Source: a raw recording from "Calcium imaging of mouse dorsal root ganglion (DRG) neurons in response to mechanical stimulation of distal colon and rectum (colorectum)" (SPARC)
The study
The authors keep ganglia (T12 to S1) connected to the distal colon and rectum ex vivo, stimulate the gut mechanically and chemically, and map which sensory neurons respond and where they lie.

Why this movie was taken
It is one of many recordings across ganglia, mice and stimuli. This is the S1 ganglion of a 20.8-week male, zymosan group. The file name suggests graded distension (steps from 15 to 60 mmHg); onset times are not recorded. VGLUT2 sensory neurons express GCaMP6f (brighter when calcium rises); only a small share of a ganglion's neurons serve the colon. Top: widefield fluorescence, reduced in size. Bottom: same field, aligned, showing each spot's rise over baseline relative to its surroundings (black none, white 6%), lightly smoothed in space and time. It hides field-wide changes; focus shifts, movement or debris can light it up, and rings or crescents when tissue shifts are probably dust. The movie has 175 frames, 0 to 34.8 s as captioned, one kept in 12 of 2100, so brief events can be missed. The scale is not recorded; the record's pixel size and frame rate do not fit this file.

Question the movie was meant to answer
Do any neurons in this ganglion change calcium during the recording, and if so where and when?

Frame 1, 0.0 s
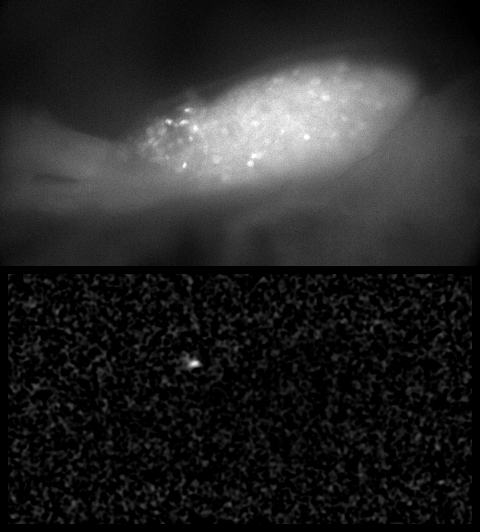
The S1 ganglion is a capsule of sensory neuron cell bodies, each wrapped by satellite glia and sending one axon that splits toward the gut or other targets and toward the spinal cord. Here it appears as an oval, tapering into a paler strand that is probably nerve or root. When the colon wall is stretched, mechanosensitive endings fire; spikes that reach the soma open voltage-gated calcium channels, and GCaMP6f in VGLUT2 neurons brightens, then fades over about a second or more as calcium is cleared. Graded distension should test which few neurons serve the bowel and at what pressure they are recruited. Zymosan, a yeast-wall irritant, is used in other work to sensitise such afferents.

Most of the ganglion is now quiet relative to its baseline. Bright somata, clustered near the tapering end and scattered through the body, show resting fluorescence, which may reflect reporter level, resting calcium or damage, and is not in itself a response. One compact spot beside that cluster, at the ganglion's margin, is already above baseline. It could be a neuron with ongoing or recent firing, but an edge or bright cell shifting slightly could mimic it. Whether it decays like a calcium transient should help decide; without a stimulus time, it cannot be attributed to distension.

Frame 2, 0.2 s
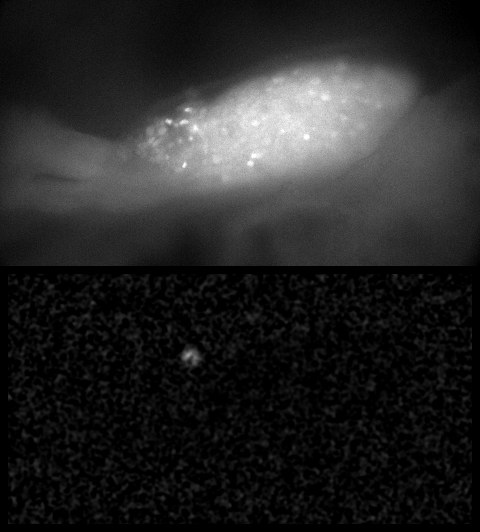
The signal at the ganglion's margin now behaves less like a firing neuron and more like something moving. Within 0.2 s the compact spot has dimmed, and in its place is a broader, notched crescent, centred farther out, at or just beyond the ganglion's edge. A soma loaded by spikes should stay put and fade within its own outline, because GCaMP6f is confined to the cell and calcium is cleared over roughly a second. Here the peak shifts, and the patch is wider than the nearby bright somata. A loose fragment or drifting particle, or local tissue movement with a focus change, is the likelier cause. Two adjacent cells active in turn remain possible but would not easily give this shape, so the earlier suggestion of a firing neuron is weakened.

No other soma, including the bright cluster beside it, rises above the background flicker, so there is no convincing neuronal response yet.

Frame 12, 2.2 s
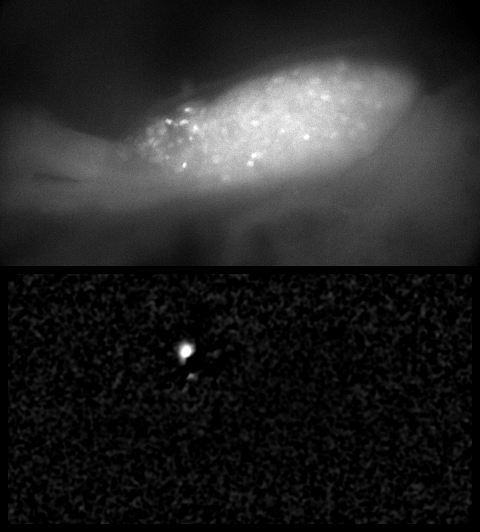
The ganglion's neurons still show no convincing calcium response; what changes is a faint, blurred body just outside the capsule, next to the bright cluster. It lies farther from the margin than at 0.2 s, and the strong rise over baseline sits on its new position. The signal brightens by 0.6 s, weakens and shifts back by 1.2 s, then returns and is strongest at 2.2 s, farthest out. A soma firing in bursts could brighten repeatedly, but it would not move out and back. A loosely tethered scrap of tissue or a detached cell, swaying in the bath flow, probably explains this better, and the return argues against a freely drifting particle.

A weaker second spot appears beside a bright soma at the margin, also faint at 1.2 s. Its rough timing with the larger signal suggests the same movement, perhaps uncovering or nudging that cell, though weak firing there cannot be excluded. Somata across the rest of the ganglion stay at baseline, with no sign of recruitment by distension.

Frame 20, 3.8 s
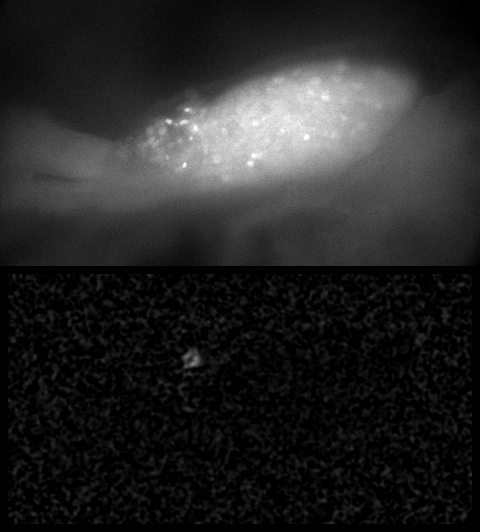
The loose body beside the ganglion swings back toward the capsule, and no neuron shows a convincing calcium response. It holds its outermost position from 2.2 to 3.2 s with a strong, nearly steady signal. By 3.6 s most of that signal is gone, and at 3.8 s only a weak, broken ring remains, nearer the margin, where the blurred body now lies. A soma clearing calcium would dim in place, usually with a decelerating tail, so a plateau followed by collapse with a shift fits a tethered scrap or detached cell returning to its usual place. The collapse looks fast for a large sensory soma, but the uncertain frame rate makes speed weaker evidence than position.

The weaker spot beside the marginal soma lasts through the same plateau and is lost with it. This shared timing strengthens a mechanical link and makes independent firing there less likely. The remaining somata stay within background flicker, so no distension-driven recruitment is evident.

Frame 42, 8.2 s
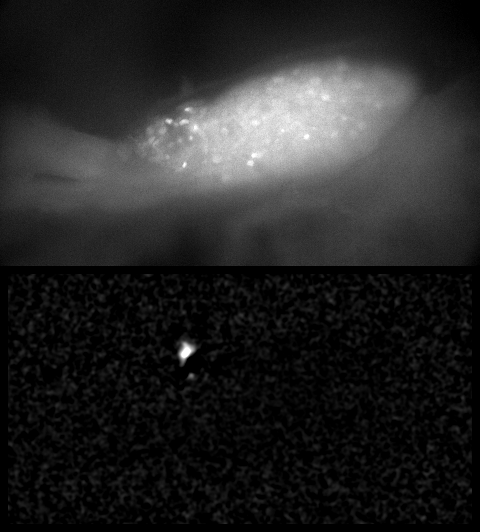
The colon is probably being distended for the first time here, and no neuron visibly answers. Between about 4.4 and 5.0 s the whole ganglion shifts by a tiny amount and stays displaced, as if a pressure change in the gut tugs it through the nerve. The pressure itself is not recorded, so this is an inference, but graded distension in this type of preparation starts at a low, 15 mmHg step (PMC6513768). The somata elsewhere stay within flicker, so this presumed step recruits no visible cell.

The loose body sways before, during and after that shift, so distension is not its main driver; bath flow is likelier. It swings far out at 4.2 s, lies near the margin by 4.6 s, moves outward as a notched crescent at 5.2 s, is compact at 6.0 to 6.8 s, and is far out again by 8.2 s, where the blurred body is visible beyond the capsule. Compact and crescent shapes like those at the start thus recur with position, so one moving object probably explains both, and two neurons firing in turn becomes less likely. The weak spot beside the marginal soma is strong with the outward swings and lost when the body is compact at the margin. That repeated pairing favours movement over firing.

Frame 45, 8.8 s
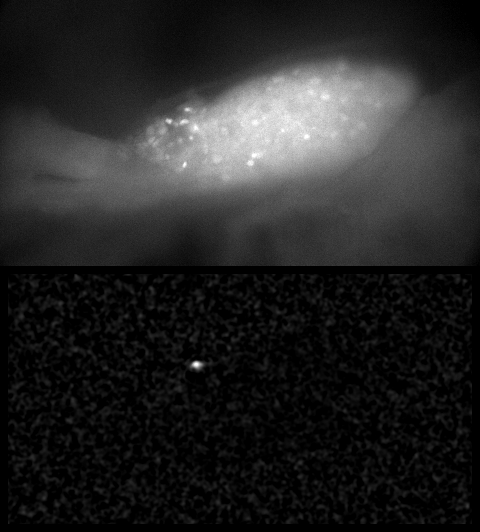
The loose body beside the ganglion swings back in to the capsule, and no neuron shows a convincing calcium response. Its outer signal is still strong at 8.4 s, collapses to a faint patch by 8.6 s as a compact spot appears nearer the margin, and by 8.8 s only that spot remains, brighter, where the blurred body now lies. Loss at one site with gain at the next fits one object changing place. The brief overlap at 8.6 s could suggest two cells, one fading as another fires, but smoothing over time would also blend the two positions.

The weak spot beside the marginal soma is nearly gone by 8.4 s, before the outer signal collapses, so their pairing is looser than I described. It probably depends on how far out the body sits, though brief firing there is not ruled out. The other somata stay within flicker, with no visible recruitment by distension.

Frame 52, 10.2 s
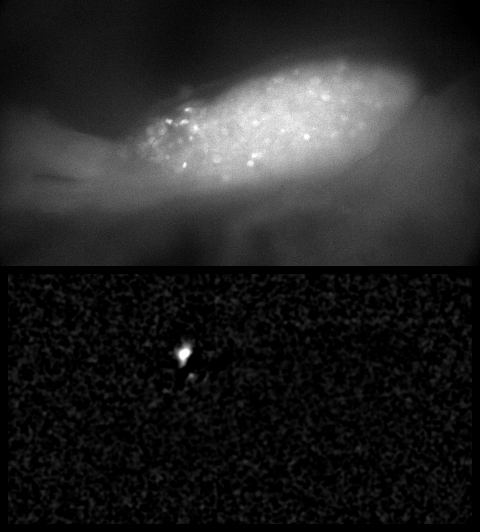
The colon has probably just been released from its first distension, and the neurons still show no convincing calcium response. The ganglion, displaced since about 5 s, settles partway back between 9.4 and 9.6 s; a hold of just under 5 s fits the 5 s steps described for this type of preparation (PMC6513768). Somata away from the loose body stay within flicker through the presumed release, so neither that step nor its end recruits a visible cell.

The loose body swings outward again. Its compact signal stays near the margin until 9.2 s, creeping slightly outward, then weakens and spreads by 9.6 s. At 9.8 s it is two faint patches, and by 10.0 s one strong patch lies farther out, over the blurred body now visible beyond the capsule. This is roughly the reverse of the inward swing at 8.4 to 8.8 s, as expected of one tethered object passing between the same positions. Two cells would have to alternate repeatedly to mimic it. The weak spot beside the marginal soma is barely detectable at 9.8 s and clear by 10.0 s, so it again appears with the outward swing. That supports a mechanical cause, though the spot is too weak to exclude some firing.

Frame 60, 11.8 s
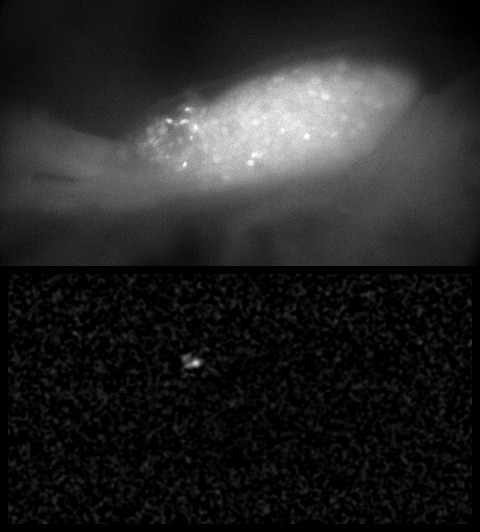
The colon is probably being distended a second time, and the neurons still show no convincing calcium response. The ganglion shifts again at about 11.0 to 11.4 s, in the same direction as at 4.4 to 5.0 s, and stays displaced. Somata away from the loose body remain within flicker, so the start of this presumed step recruits no visible cell.

The loose body makes a partial wobble and then swings back to the capsule. Its outer signal is strong at 10.2 to 10.4 s, dims and shifts slightly along the margin at 10.8 s, and recovers with a changed outline by 11.0 to 11.2 s. By 11.6 s it is a weak, broken patch closer in, and at 11.8 s a compact spot is forming at the margin beside the fading remnant. A soma that fired again could also dip and recover, but the altered outline and inward step fit a tethered scrap that turns as it sways. The weak spot beside the marginal soma dims at 10.6 to 10.8 s, returns, and is almost gone by 11.8 s, following the body even through this smaller wobble. That strengthens the mechanical link, though weak firing is not excluded.

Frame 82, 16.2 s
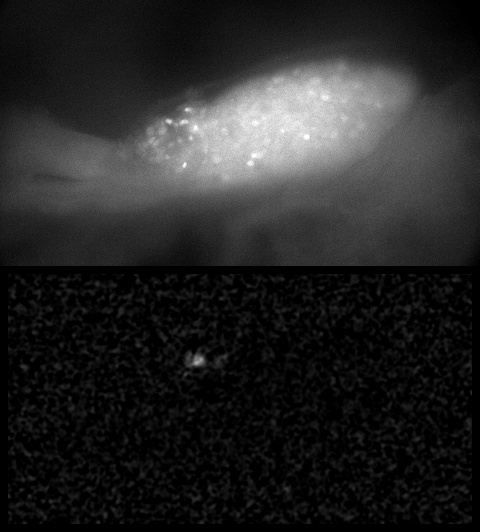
One neuron in the ganglion has probably fired for a little over a second, the first candidate response away from the loose body. A small, compact spot appears at 13.8 s beside the bright pair of somata near the lower margin, peaks at 14.0 s, wavers but stays up until 15.0 s, and is gone by 15.4 s, always in the same place. Staying up rather than simply decaying suggests several spikes spread over that second, each adding calcium before pumps had cleared the last. It is faint, about 2% above baseline, but lasts well beyond the flicker. The ganglion has been displaced since about 11.2 s, so the bout falls midway through the presumed second distension; with no shift when it starts or ends, movement explains it poorly, but it is not locked to the onset either.

The ganglion settles back at about 16.2 s, probably as that distension is released, and no soma responds.

The loose body keeps wobbling close to the capsule: compact at 12.6 s, a notched crescent farther out by 14.0 s, compact again at 14.8 to 15.4 s, and broad and split at 16.2 s. A faint arc appears beside the marginal soma at 13.8 to 14.2 s with the outward wobble, again suggesting movement.

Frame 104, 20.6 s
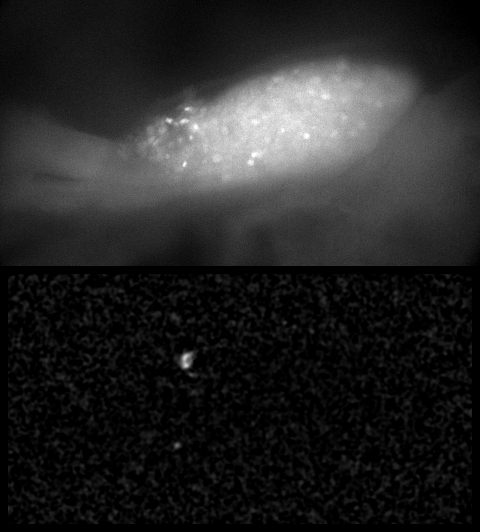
A second neuron has probably begun to respond, at the lower margin of the ganglion's tapering end. A small round spot just beyond a bright soma there, on the opposite side of the ganglion from the loose body, is barely detectable at 19.0 to 19.8 s, slips back at 20.0 s, then rises through 20.4 to 20.6 s in the same place. A compact rise in one place fits calcium entering a soma as spikes begin, though a slight local focus shift remains possible. The ganglion shifts again at 17.6 to 17.8 s, more strongly than before, so a third distension has probably started; the cell's clear rise lags it by almost 3 s.

The cell beside the bright pair fires again. Its spot returns at the same site from 17.4 s, is clearest at 17.8 to 18.2 s and trails off by about 19 s. The onset nearly coincides with the shift, which could suggest movement, but the spot fades while the ganglion stays displaced and the 14.0 s bout came with no shift, so brief firing is likelier.

The loose body keeps swaying near the capsule: compact at 17.0, 18.4 and 19.8 s, split at 17.6 and 19.2 s, and farther out as a crescent at 20.6 s, with a faint arc beside the marginal soma.

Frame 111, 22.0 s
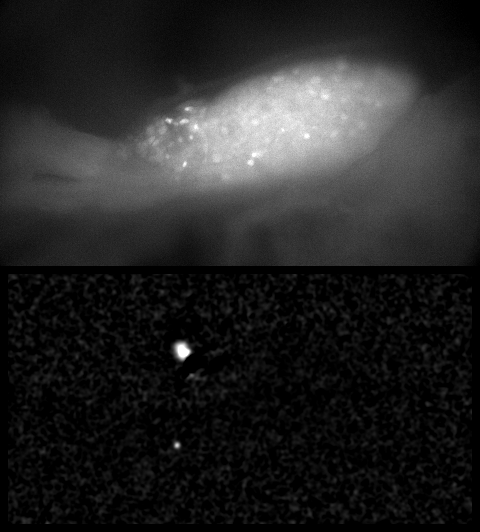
The neuron at the lower margin of the tapering end is now probably firing repeatedly, making it the strongest candidate response so far. Its spot stays compact and fixed while brightening gradually from 20.6 to 22.0 s, rather than fading as after a few spikes. GCaMP6f would build up this way if spikes kept bringing in calcium faster than the soma cleared it. The loose body swings in and out again meanwhile, yet this spot does not follow it, arguing against shared movement. The ganglion itself holds still in its displaced position throughout, so the rise is not a product of tissue shift. It comes during the presumed third distension and was absent during the first two, as a high-threshold afferent might behave, but the late start leaves spontaneous firing equally possible.

The cell beside the bright pair of somata fires a third time: its spot is up at 20.8 to 21.2 s, clearest at 21.0 s, and lost by 21.8 s. Three short bouts at one site make brief firing likely, although the signal is faint.

The loose body reaches the capsule by 21.2 s and swings far out by 21.8 s, with the faint mark beside the marginal soma again accompanying it.

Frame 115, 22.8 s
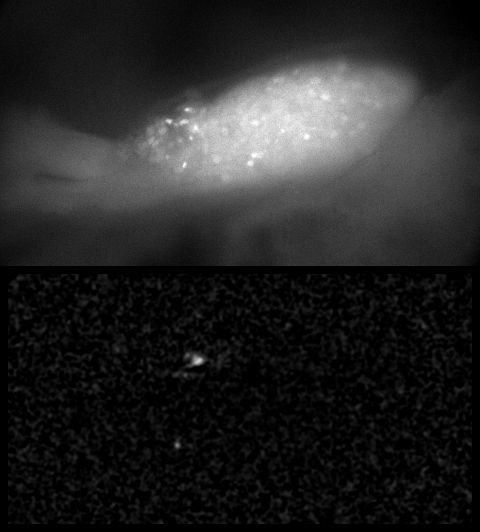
The neuron at the lower margin of the tapering end is probably clearing some of its calcium as firing slows, just as the third distension appears to be released. Its spot holds its brightness to 22.2 s, then dims through 22.4 and 22.6 s, and at 22.8 s still keeps more than half of its peak, without moving or changing shape. The ganglion settles back at about 22.6 s. A fall in drive from the gut would let pumps and exchangers remove calcium faster than spikes admit it, giving this partial fade. A caution is that the tissue shift and the loose body's inward swing come at the same moment, so a focus change could contribute; the spot's earlier rise, however, came while the ganglion was still. What remains above baseline suggests that the cell has not stopped altogether.

The loose body stays far out until 22.2 s, dims at 22.4 s, splits between two positions at 22.6 s and lies nearer the capsule by 22.8 s. The faint mark beside the marginal soma breaks up with it, again suggesting movement. The cell beside the bright pair is quiet, and other somata stay within flicker.

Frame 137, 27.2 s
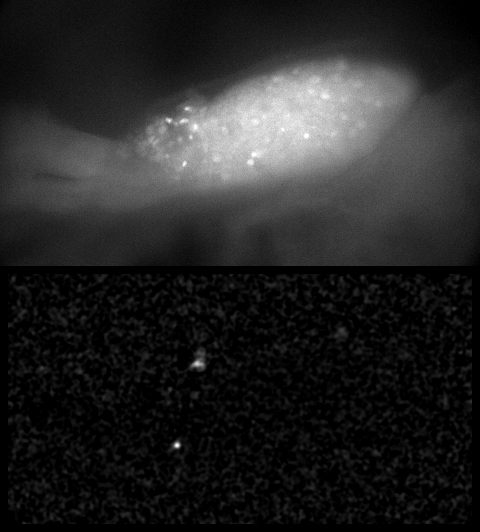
The neuron at the lower margin of the tapering end is probably still firing, in bouts of varying strength. Its spot never returns to baseline: it recovers by 23.2 s, jumps at 24.2 s, dips at 24.8 to 25.0 s, then climbs unevenly, with further dips at 25.8 and 26.6 s, to its brightest yet at 27.0 s, about 7% above baseline and always in the same place. Repeated dips and recoveries are what a soma would show if spikes came in clusters and pumps gained ground between them. The ganglion shifts again at about 24.2 s, the largest shift so far, probably a fourth and highest distension. The jump at 24.2 s may therefore be recruitment, with some focus change. But the cell was already bright in the gap between the presumed steps and varies widely while the ganglion is still, so pressure alone does not set its firing.

The loose body lies farther out at 23.6 s, closer in from 24.2 to 26.4 s, and begins to split outward at 27.2 s. The neuron has now been bright with the body both far out and near the capsule, which weakens the shared-tilt explanation.

A faint, broad patch on a bright soma at the upper margin of the blunt end creeps up through the interval. So slow a change suggests focus or an edge shift more than firing. The cell beside the bright pair does not recur.

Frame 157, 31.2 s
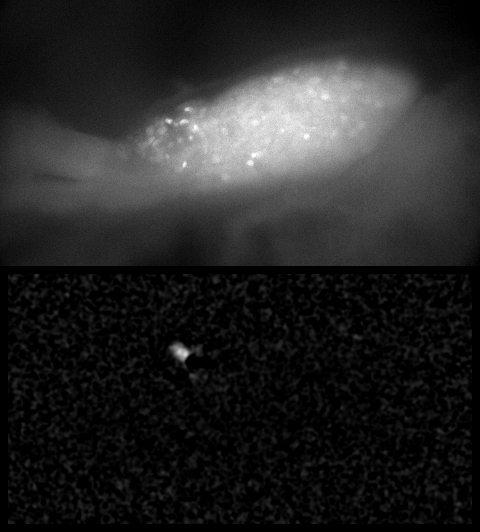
The neuron at the lower margin of the tapering end has probably stopped firing and cleared its calcium load. From its peak at 27.0 s the spot dims in place by 27.8 s, is close to the flicker by 28.6 s, is lost by 29.4 s and has not returned by 31.2 s. A fall over about two seconds is what a soma would show once spiking ceased, leaving pumps and exchangers to remove the calcium. The bout thus lasted about 8 s. The ganglion settles back only at 29.0 to 29.2 s, so the cell began to fade nearly 2 s before the presumed fourth distension ended. Release therefore did not end the bout; adaptation under sustained stretch or the close of spontaneous firing fits better.

The broad patch near the upper margin of the blunt end weakens after the ganglion moves back but never quite goes, lingering to 31.2 s. A slow change that partly follows tissue position is probably a focus or edge effect.

The loose body is near the capsule at 28.6 to 29.2 s, broadens at 29.8 s, is compact again at 30.6 s and swings far out by 31.2 s. The neuron stays dark through the later swings, further separating its signal from that movement.

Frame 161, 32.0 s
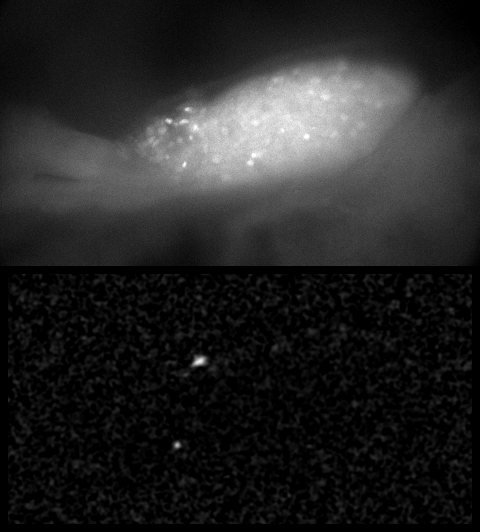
The neuron at the lower margin of the tapering end has probably started firing again, so its silence from about 29 s was a pause rather than the end of its activity. At the same site, its signal is absent at 31.2 s, faint at 31.4 s, clear by 31.6 s, and bright at 31.8 to 32.0 s. This rise is quicker than the build-up from 20.6 s, as expected if a denser burst of spikes let calcium into the soma faster. The ganglion does not shift here, as it did at each presumed distension, and has lain still since it settled back at about 29.2 s. The burst therefore has no sign of a new pressure step behind it; spontaneous bursting or an after-discharge following strong stretch is likelier. A quick return to exactly one place, in still tissue, also weakens slow focus drift and a passing speck as explanations.

The loose body swings in to the capsule over the same interval. At 22.2 to 22.8 s, however, an inward swing accompanied dimming of this neuron, so shared movement explains the signal poorly. No other soma rises clearly above the flicker.

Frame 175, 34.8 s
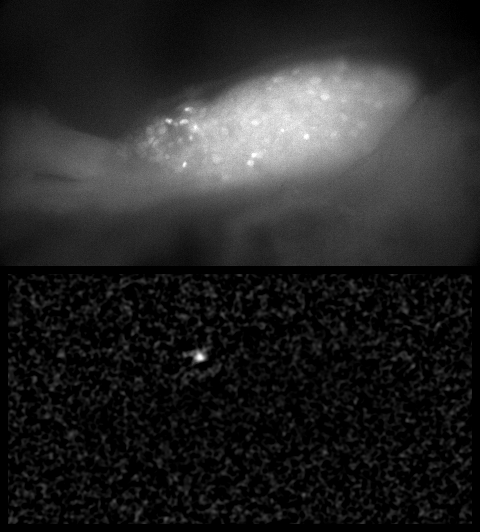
The neuron at the lower margin of the tapering end has probably stopped firing again and cleared its calcium, closing a second, shorter bout. Its spot dims by 32.4 s, holds to 32.8 s, is faint at 33.0 s and sinks into the flicker between 33.4 and 33.8 s, staying there to the end. The bout lasted roughly 2 s, against about 8 s for the first, and its quick rise followed by a slower fade resembles a brief burst whose calcium load is then pumped out. The ganglion lies still throughout, so no step or release marks its end.

The loose body swings outward at 33.0 s, returns to the margin from 33.4 to 34.4 s and edges out at 34.8 s. The neuron is dark with the body back where it lay while the neuron was bright, so the two signals are separate.

By the end, this cell is the clearest responder, and the cell beside the bright pair, with three faint short bouts, is a second, less certain one. The long bout began during the third presumed distension and the short one came after the last, so the two together do not establish that stretch drives the cell. Stronger flicker at 34.8 s, probably from smoothing at the movie's end, could hide a weak response.

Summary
Stretch of the colon wall makes sensory endings fire. Spikes that reach the soma in the ganglion open calcium channels, so GCaMP6f brightens in place, then fades as pumps and exchangers clear the calcium. Most neurons here stayed at baseline throughout. One neuron at the lower margin of the tapering end probably fired in two bouts. Its calcium was faintly up from 19.0 s, rose clearly from 20.4 s, dipped at 22.8 and 25.0 s, peaked at 27.0 s and was near the flicker by 28.6 s. It rose again from 31.4 s and was gone by about 33.6 s. A second neuron beside the bright pair of somata probably fired three short, faint bouts, at 13.8 to 15.0, 17.4 to about 19 and 20.8 to 21.2 s. The whole ganglion shifted slightly and held at about 4.6 to 9.4, 11.2 to 16.0, 17.6 to 22.4 and 24.2 to 29.0 s, with the later shifts larger. That probably marks four distension steps, since 5 s steps of 15 to 60 mmHg are used in this type of preparation (PMC6513768). The strongest signal, beside the bright cluster, kept changing position and shape, so it is probably a tethered scrap or detached cell, not firing.

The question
Yes, probably two neurons. The cell at the lower margin of the tapering end changes calcium from about 20.4 to 28.4 s and again from 31.4 to 33.4 s. Its fixed place, and its independence from the loose body's swings, support firing over movement. The cell beside the bright pair is fainter, but it recurs at one site, and that site also lights up in another distension recording and a shear-flow recording of this ganglion. The broad patch at the blunt end crept up slowly, lingered to the end and partly followed tissue position, so it is probably a focus or edge effect. Whether distension caused the firing stays open. The first cell was silent in the presumed first and second steps, active in the third, the gap and the fourth, faded before the fourth ended, and fired again with no step. In the other distension recording the same site also lights up before the first shift and after the last, so some of its firing is probably spontaneous. Weak or brief responses may be missed.

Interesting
1. The clearest responder built up calcium over about two seconds in its first bout but rose within about half a second in its second, about 2 s after the last presumed step. The second may be an after-discharge, sensitised firing or spontaneous bursting. I am fairly sure of the two bouts, not of the cause. Aligning the full-rate trace with the pressure record, and repeating the steps before and after zymosan, would test this.

2. The cell beside the bright pair fires only briefly, in the presumed second and third steps, and is quiet in the fourth and largest, which a simple stretch-coding afferent should not be. The same site is active in a shear-flow recording. An earlier study found no S1 afferents answering both shear and distension (PMC6513768), so this would be either an unusual afferent or a spontaneously active cell. Confidence is moderate that it fires, low on its class. Repeated distension and shear with pressure logged, plus tracing from the colon, would decide.

3. Bright somata crowd the tapering end yet stay steady. They could express more reporter, hold high resting calcium or be damaged by dissection. I am fairly sure they are steady, unsure why. A viability dye, a ratiometric calcium dye and a final potassium depolarisation would separate these causes.

